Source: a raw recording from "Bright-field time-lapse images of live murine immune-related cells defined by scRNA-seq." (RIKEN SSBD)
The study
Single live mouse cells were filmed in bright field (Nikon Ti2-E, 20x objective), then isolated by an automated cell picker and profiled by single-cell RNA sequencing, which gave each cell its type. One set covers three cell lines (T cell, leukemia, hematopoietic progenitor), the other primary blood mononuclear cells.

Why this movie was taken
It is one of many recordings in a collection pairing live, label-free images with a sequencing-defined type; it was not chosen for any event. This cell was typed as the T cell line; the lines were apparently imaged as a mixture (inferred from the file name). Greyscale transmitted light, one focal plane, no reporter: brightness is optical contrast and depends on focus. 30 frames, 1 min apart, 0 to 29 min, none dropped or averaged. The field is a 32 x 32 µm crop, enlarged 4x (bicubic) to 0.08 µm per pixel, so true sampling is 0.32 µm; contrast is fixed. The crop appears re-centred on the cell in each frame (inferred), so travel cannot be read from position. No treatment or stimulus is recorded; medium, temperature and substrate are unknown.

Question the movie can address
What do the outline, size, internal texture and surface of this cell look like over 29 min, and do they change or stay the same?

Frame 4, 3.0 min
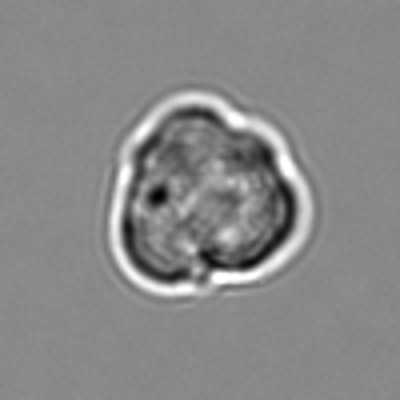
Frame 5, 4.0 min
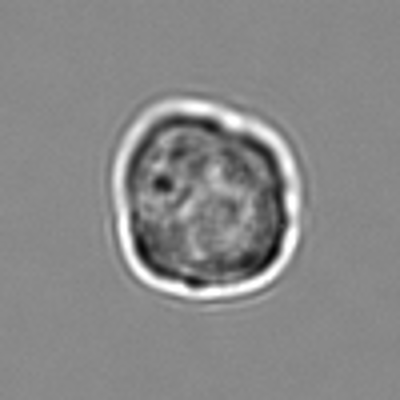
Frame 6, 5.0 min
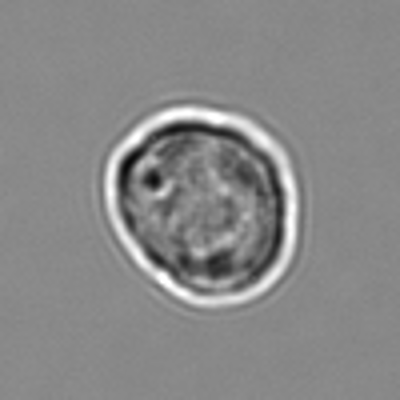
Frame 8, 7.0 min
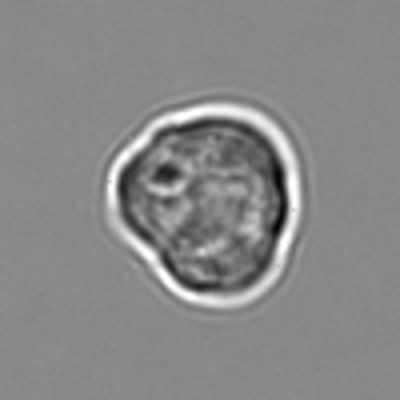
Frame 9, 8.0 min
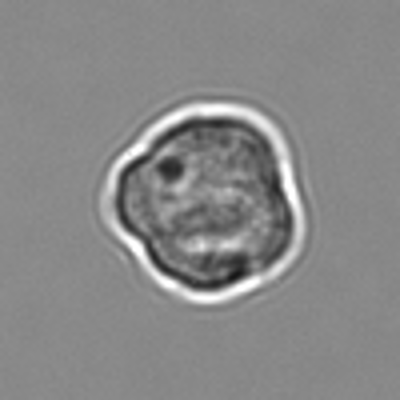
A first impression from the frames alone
One pinch may travel around the cell, which would make these a circulating contraction instead of separate notches. Seen: read by eye against the cell centre, the cleft at 3 min, the kinks at 4 and 5 min, the flank dent at 6-7 min, the notch at 8 min and the step at 9 min lie progressively farther around the edge in one direction, about 75 degrees in 6 min. After a gap at 10-11 min, when that flank is smooth or flat, the notch at 12 min and the drawn-in shoulder at 13 min continue the same way. The dark body goes the same way but only about 30 degrees from 3 to 9 min, so turning of the contents explains only part of it. The notes mostly treat these as separate pinches. Known: circulating constrictions or blebs (circus movements) occur in some rounded cells. Inference: contraction may pass from one stretch of cortex to the next. Identity between 1 min frames is not proven, and the notch at 15-16 min moves slightly the opposite way.

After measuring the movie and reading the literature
Dents drift around one T cell's edge
In one rounded T-line cell, dents on the rim twice lined up along a steady sideways path, but we cannot show that either was a single pinch moving through the cell's surface rather than separate dents or a turning cell.

The tests that would settle this claim cannot be run on these data: imaging fast enough to follow one dent, a mark on the membrane, and a myosin or actin reporter. Three tests that could be run came out against the reader's single travelling pinch: identity at 4 min, travel relative to the contents at 5-9 min, and continuation to 13 min.

What is seen, in 1 of 6 cells, is two spells of drifting dents. In the first, the notches the reader named advance clockwise from 79 deg at 3 min to 159 deg at 9 min, about 12 deg/min. This alignment beats shuffled frame orders (p about 0.01) but is borderline once all windows are searched (p 0.05).

One object is much less secure. From 1 to 4 min a second dent sits on the left flank beside the bottom cleft. At 4 min the claimed notch is a trace and the flank dent is deeper; at 5 min one dent lies between them. From 5 to 8 min the notch moves 8.8 deg/min and the dark body inside 7.2, and after subtracting rotation no travel is detected at 5-9 min, though four or five frames give little power. From 9 to 13 min there is no progression. In favour of the reader, the 1-9 min window keeps p 0.048 relative to the dark body; 3-8, 3-9 and 1-8 min do not reach 0.05.

The second spell, chosen after looking, is 19-23 min: a dent moves anticlockwise from 350 to 284 deg while the dark body turns more slowly the same way (p 0.017-0.033 after subtraction). But the whole outline shifts 56 deg in the same frames, so a turning cell or surface explains it as well as a travelling contraction. No window correction was run for it.

I infer local dents on a deformable surface, some drifting, with slow turning of the cell or its contents. Contraction, membrane flow and rolling are untested. Enlargement and contrast scaling could not produce the drift, but one-minute sampling could join separate dents, a single focal plane could disguise tilt, and re-centring hides travel over the dish.

None of 5 other movies gave a clear counterpart, with outlines there unchecked. Contraction waves around rounded mouse blastomeres are published (PMC8982894), as are curvature waves in non-adherent Dictyostelium (PMC3305346). The record mentions nothing similar and no paper was found. At best this is a possible further case in one T-line cell.

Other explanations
(1) One travelling cortical constriction (the reader's). For: alignment over 1-9 min, body-frame p 0.048. Against: identity break at 4 min, 5-9 min not separable from rotation, no continuation. About 15% for 3-9 min, under 5% for 3-13 min.
(2) Cell turning or rolling with surface dents carried along. For: dent and dark body move the same way in both spells; the whole outline turns with the dent at 19-23 min. Against: at 3-9 min the outline lags have mixed signs (-8, -19, 5, 6, -9, -8), and at 19-23 min the contents turn less than the outline. About 15-20% as sole cause of the early spell; the leading rival for 19-23 min.
(3) Dent fixed to the substrate or made by a passing lobe while the cell moves. Re-centring hides travel; untestable here. About 5%.
(4) Data-handling artefact. Bicubic enlargement and fixed contrast cannot move a dent by tens of degrees, and no frames were averaged. Tracing and centre checks argue against a measuring error; under 3%. But the 1 min sampling can make separate dents look like one, and a single focal plane can turn out-of-plane tilt into apparent travel; these are not excluded.

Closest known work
Nearest opened: PMC8982894 (passages): periodic cortical waves of contraction travel around rounded mouse blastomeres, tracked by outline-curvature kymographs, period about 80-150 s. Same: rounded mouse cell, deformation moving round the edge. Differs: embryo cells, repeated periodic waves. What is left as new here: only the setting, two non-periodic drift spells in one T-line cell, mechanism unknown.
PMC3305346 (opened): curvature waves on non-adherent Dictyostelium at about 35 um/min, absent without myosin II. Differs: convex peaks, front to back, about 20 times faster.
PMC12148041 (opened at passages): actomyosin waves travel over and deform swimming fly fat body cells; it says earlier lymphocyte work found only a minor role for deformation. Differs: cell type, reporter.
PMC2808253 (opened at passages): nocodazole-treated T cells bleb; passages seen describe no circulation.
PMC7499394 (lymphocyte swimming): tried, not available.
Circus movements: recalled; searches returned no direct lymphocyte report.

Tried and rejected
Rigid outline rotation for 3-9 min: lags have mixed signs. Annulus texture rotation: signs differ between radii at 3-8 min (+29, +27, -14, -14) and correlations are poor, so not usable for membrane turning. Random-rotation null: destroys persistence, so order shuffles preferred. Exact tests on four frames cannot go below about 0.083, so failure there does not prove absence. My first reading that 19-23 min was a dent outrunning the cell was withdrawn because the whole outline turns too. Cross-movie hits not accepted without checked outlines.

